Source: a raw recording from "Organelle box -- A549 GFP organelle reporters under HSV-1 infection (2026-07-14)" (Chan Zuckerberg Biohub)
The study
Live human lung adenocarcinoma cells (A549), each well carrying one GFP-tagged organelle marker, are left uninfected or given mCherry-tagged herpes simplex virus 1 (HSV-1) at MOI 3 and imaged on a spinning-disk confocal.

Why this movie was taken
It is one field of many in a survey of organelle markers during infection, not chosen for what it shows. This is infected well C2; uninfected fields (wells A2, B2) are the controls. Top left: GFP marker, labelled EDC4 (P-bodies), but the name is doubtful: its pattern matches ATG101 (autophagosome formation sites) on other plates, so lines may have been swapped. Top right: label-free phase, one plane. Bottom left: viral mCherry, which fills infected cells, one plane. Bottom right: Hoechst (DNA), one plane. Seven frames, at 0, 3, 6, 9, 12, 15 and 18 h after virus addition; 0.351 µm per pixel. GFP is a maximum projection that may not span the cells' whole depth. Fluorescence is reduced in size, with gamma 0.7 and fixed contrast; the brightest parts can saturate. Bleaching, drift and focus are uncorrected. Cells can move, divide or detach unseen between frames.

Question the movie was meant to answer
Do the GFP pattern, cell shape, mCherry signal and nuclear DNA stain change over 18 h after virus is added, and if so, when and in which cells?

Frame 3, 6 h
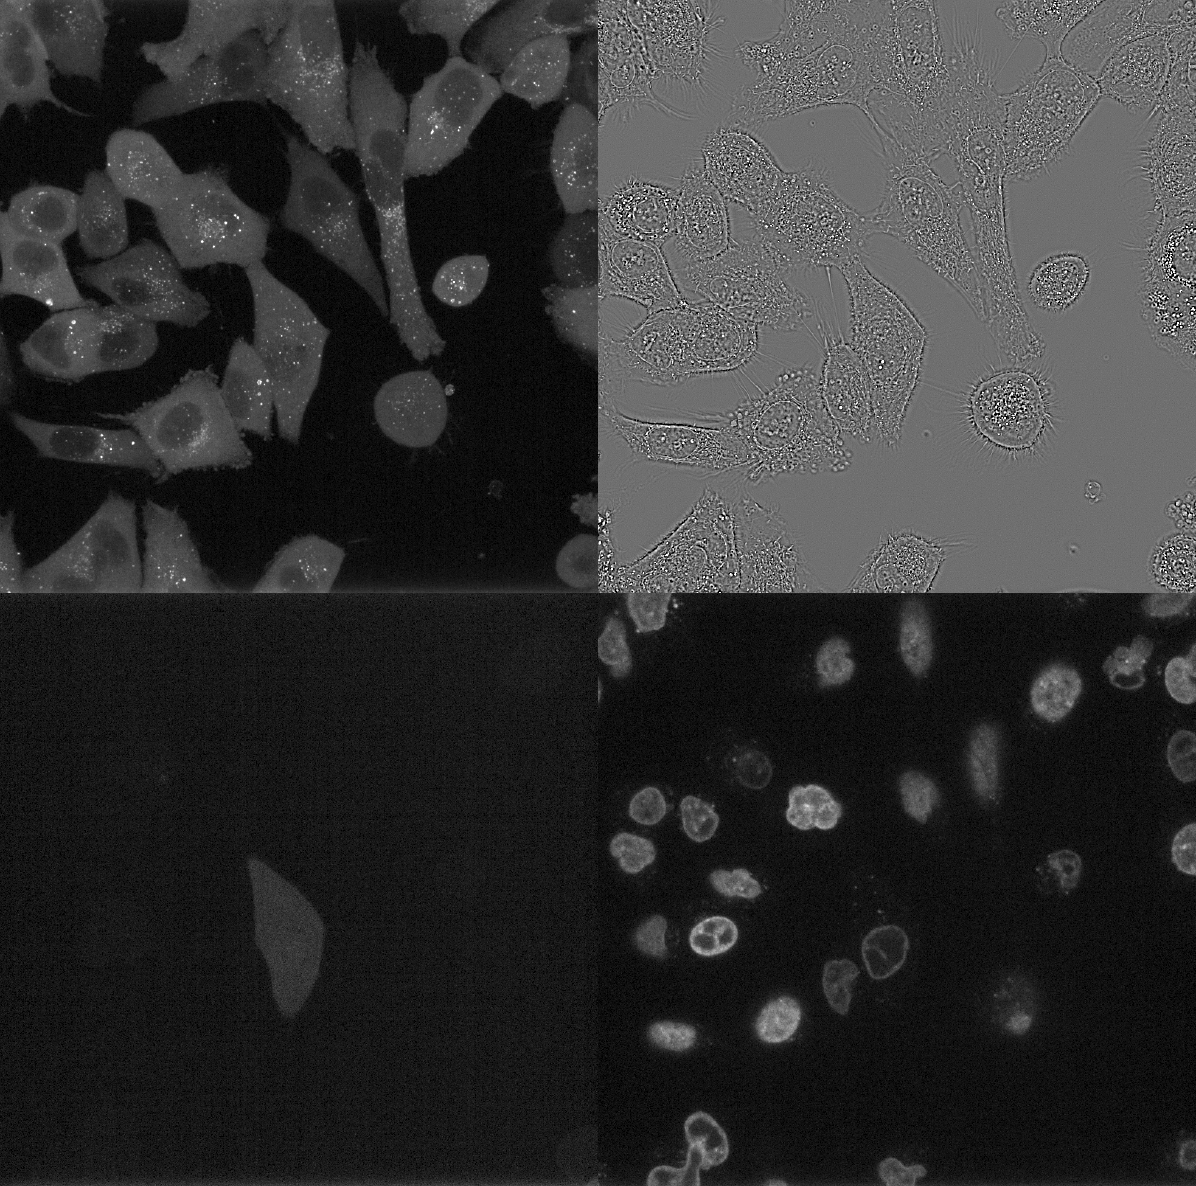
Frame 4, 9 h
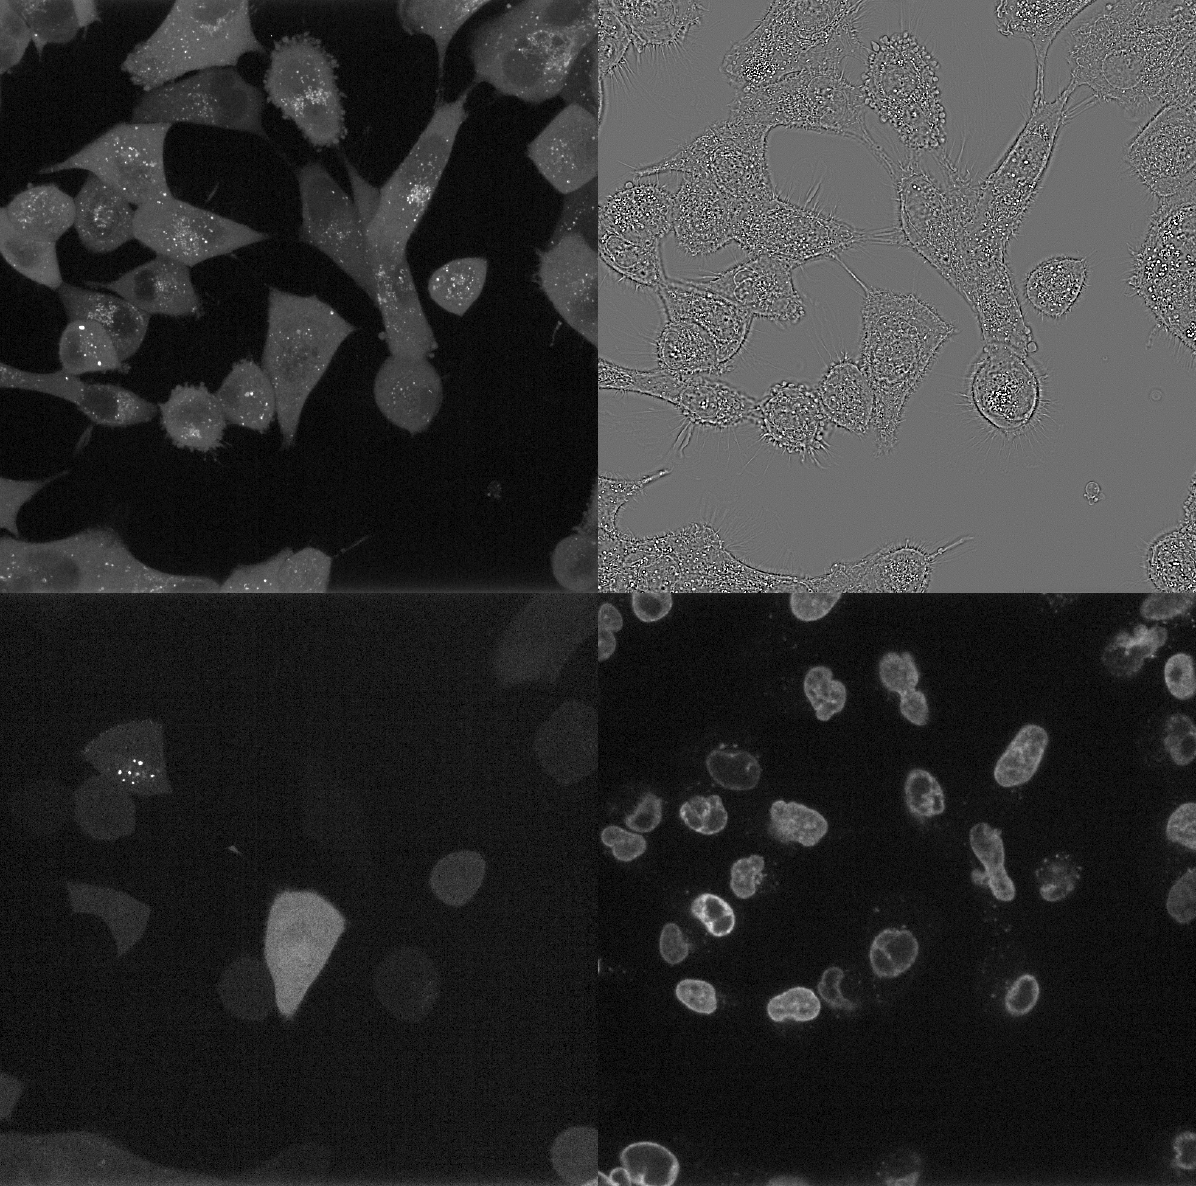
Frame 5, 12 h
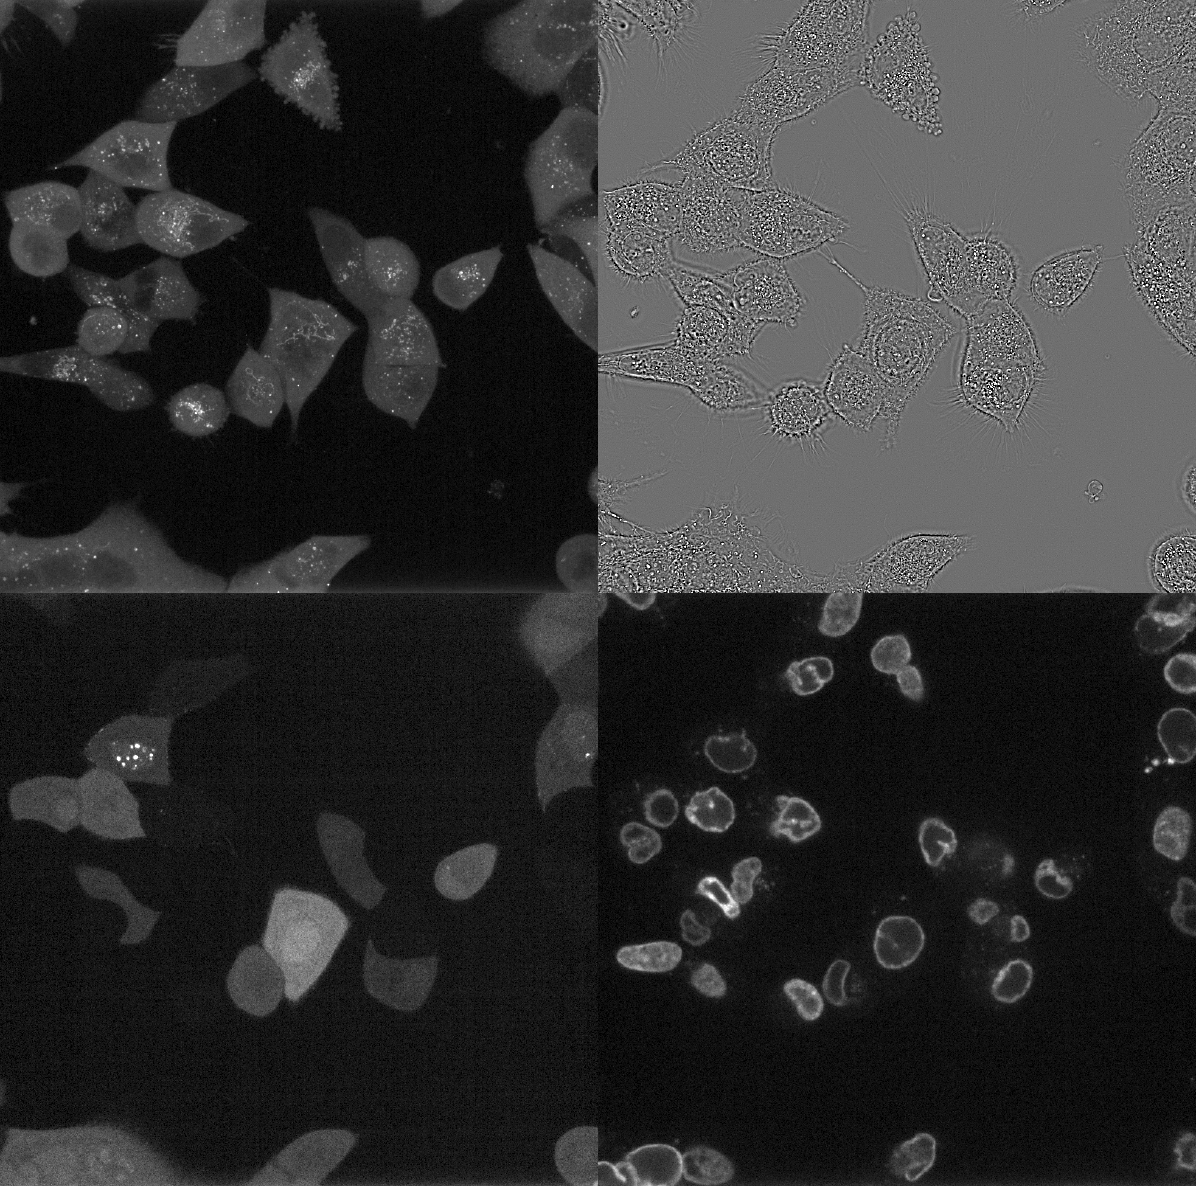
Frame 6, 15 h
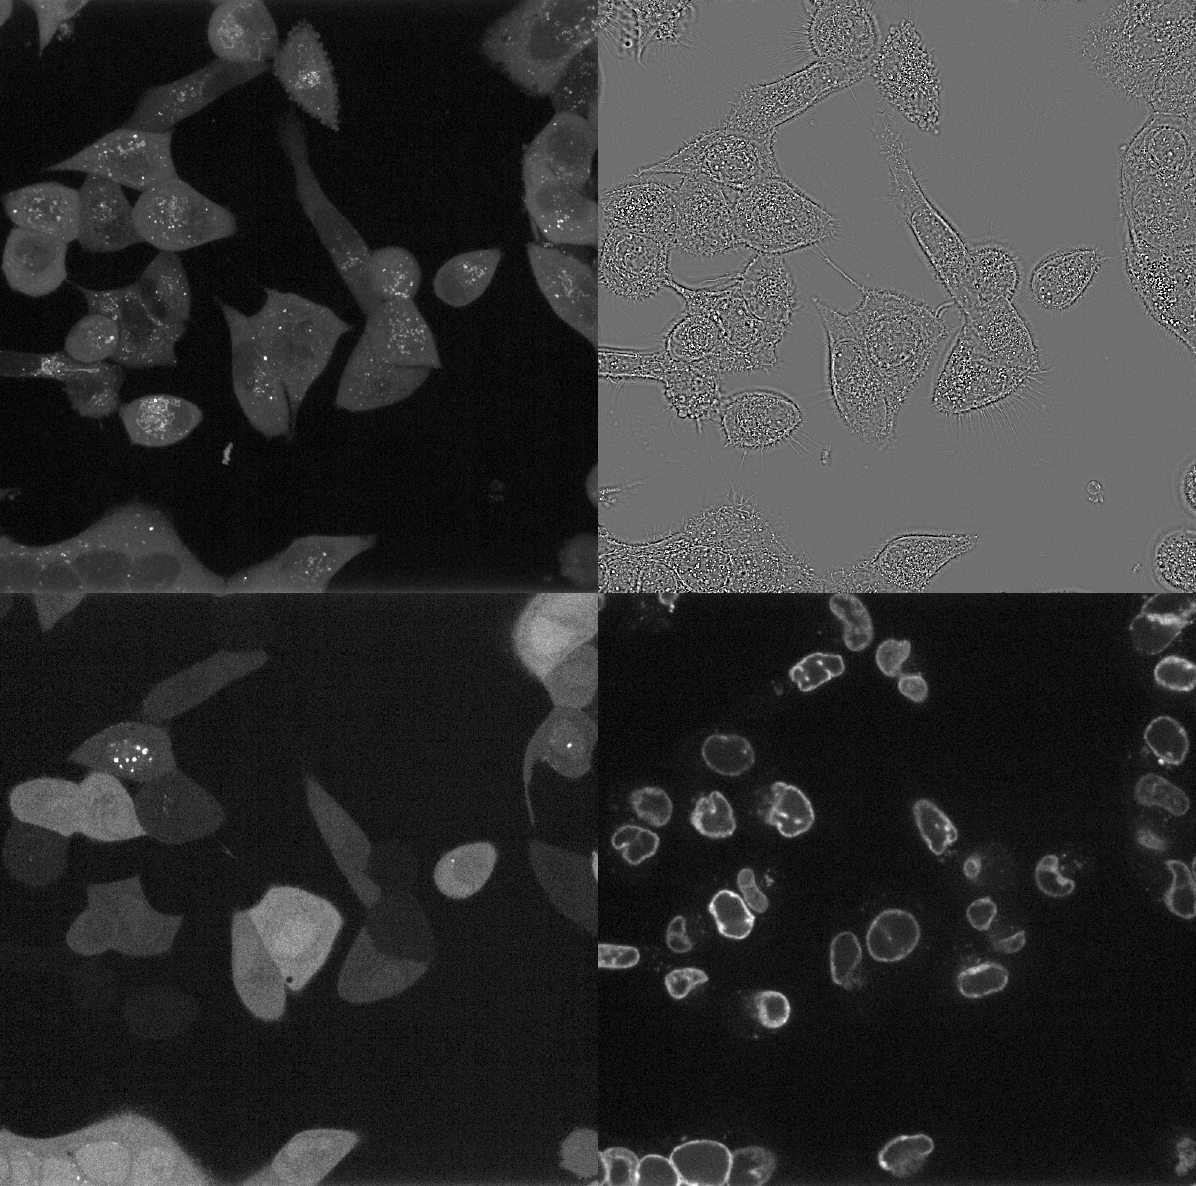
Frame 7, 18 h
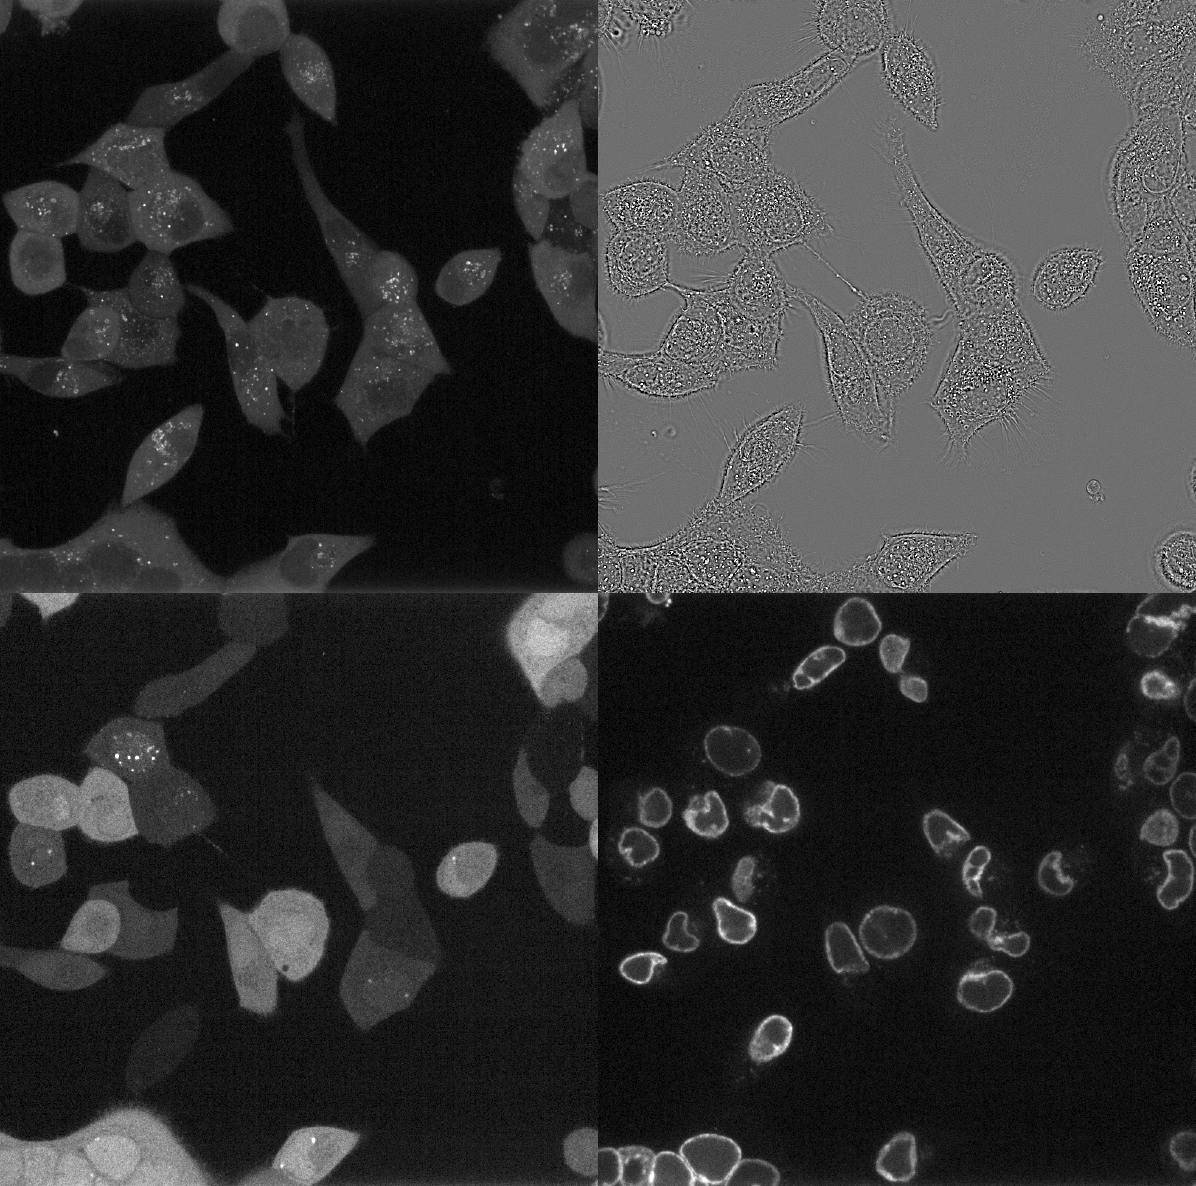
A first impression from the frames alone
GFP marker passes from puncta to winding perinuclear strands and back, cell by cell, only in infected cells. Seen: at least eight mCherry-positive cells carry strands or loops at different hours. Most have returned to puncta or diffuse signal by 18 h. Strands were not seen in negative cells or in the uninfected fields inspected. Known: HSV-1 restrains autophagy through ICP34.5 and degrades mRNA through vhs, and neither effect obviously predicts a filament or network. Inference: the protein may decorate a membrane remodelled at one stage of infection, with each cell following its own clock. Aligned puncta or a tag artefact remain possible, and the marker's identity is doubtful.

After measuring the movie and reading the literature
Autophagy-like marker forms threads in some herpes-infected cells
In about ten lung cells from two of four wells' fields exposed to herpes simplex virus, a green marker normally seen as dots appeared as winding threads or loops near the nucleus, while none were recognised in two uninfected fields, too few to prove that infection is the cause.

The tests that would settle cause and mechanism could not be run: no sequencing of the tag, no membrane marker, no raw stacks, no untagged GFP and only 3 h sampling. Two tests went against the first reader: there is no fixed delay from mCherry onset, and one of seven threaded cells has no significant mCherry.

What is seen: in uninfected A549 cells the marker is round dots near the nucleus over a diffuse background. In the infected field dots prevail to 6 h. From 9 to 15 h, seven cells carry continuous winding lines, branches or loops: one at 9 h, three at 12 h, three at 15 h. Five of six followable cells are dotted or diffuse at the next frame; the respread cell is still clumped at 18 h. Three D_2_2 cells, in another well, show threads or loops, but for two of them the movie ends before any return.

In shuffled tiles from the middle frames, 9 of 48 infected tiles were clear threads and 0 of 24 uninfected. All nine came from two of the four infected movies. By movie this is 2 of 4 against 0 of 2, not significant. An automatic ridge measure failed to separate the groups. I had seen several fields before scoring. So the threads are well supported; their restriction to infected cells is only suggested.

Lags from first detectable mCherry to threads ran from 0 to about 6 h. Weak mCherry in three threaded cells means that threads may arise about when the reporter appears, but this is coarse.

Could processing produce it? A maximum projection can join dots at different depths, and one that misses part of the cell can hide threads. Lone loops and branches are hard to make that way; the apparent return to dots is less safe.

The preferred reading, an inference, is that the protein coats tubular Golgi or recycling-endosome membrane. The nearest opened paper, PMC8262985, shows recycling-endosome tubules in HSV-1-infected cells, but only after CHMP4C depletion. An ATG101-ATG9A link gives a possible route (abstracts). Filaments of the tagged protein, a response to retraction, and rare normal tubules remain open. The central cell stays spread through its threaded phase, which argues against simple rounding. What is left as new is the thread pattern of this marker without depletion, seen in ten cells, with cause untested. Next: sequence the tag, add Golgi and transferrin-receptor markers, image every few minutes in full depth, and score more uninfected fields blind.

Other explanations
1. Projection or crowding artefact: a maximum projection can join dots from different depths into a line, and a stack missing some depth can make threads vanish. It probably explains dense clusters and automatic chains; unlikely for lone loops and branches. About 0.15 for the threads, more (about 0.25) for the apparent return to dots. Raw stacks were not available.
2. Protein filament or aggregate of the tagged protein: not excluded, about 0.25. Test: GFP-only line; not available.
3. Response to retraction or stress rather than a viral step: infected fields retract, controls mostly do not, so shape and infection are confounded. Against: central cell stays spread; the few rounded control cells seen held dots. About 0.25.
4. Rare normal tubules missed in controls: two fields and 48 scored tiles cannot exclude a frequency of a few percent. About 0.25.
5. mCherry bleed-through: unlikely, as threads occur where mCherry is near background and has no thread pattern.
6. Whole-field defocus: unlikely as the cause of threads, since sharp dots and threads share frames.
These overlap and need not sum to one.

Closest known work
Nearest opened: PMC8262985 (tubule passages). HSV-1 uses recycling-endosome membrane as envelope; in infected, CHMP4C-depleted HeLa cells about 25% show long thin CD71-positive tubules from the MTOC region. Same: thin tubules near the nucleus in HSV-1-infected cells. Differs: needs depletion, other marker, other cell line, no time course in one cell. Left as new: threads of this doubtful (perhaps ATG101) marker without depletion, and their change within single cells.
Abstract or opening only: PMC5891424, ATG9A on SNX18-induced recycling-endosome tubules, no virus. PMC9931213 and PMC11062386, ATG9A binds ATG13:ATG101, biochemistry. PMC5572415, HSV-1 perturbs the Golgi in neurons. PMC9417302, STING-linked LC3 on ERGIC membrane. PMC13086666, LC3-positive tubules after a chemical.
Seven title-and-abstract searches found no report of ATG101 or EDC4 threads in HSV-1 infection; that is weak evidence of absence.

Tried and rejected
Automatic ridge/skeleton length at several thresholds: no separation, a negative result that also means I have no validated automatic detector. First script printed nothing. Shuffled tiles scored by eye instead: only semi-blind, as I had viewed several fields, and candidates came from the same unspecific detector. 'Fixed delay from reporter onset': came out against, lags 0 to about 6 h. 'Only in mCherry-positive cells': not upheld (6 of 7; mCherry-negative cells were not counted systematically). 'Only in infected cells': not established. GFP saturation negligible, at most 0.023% of pixels. Cannot be run here: tag sequencing, membrane co-markers, raw z-stacks, minute-scale imaging, untagged GFP.

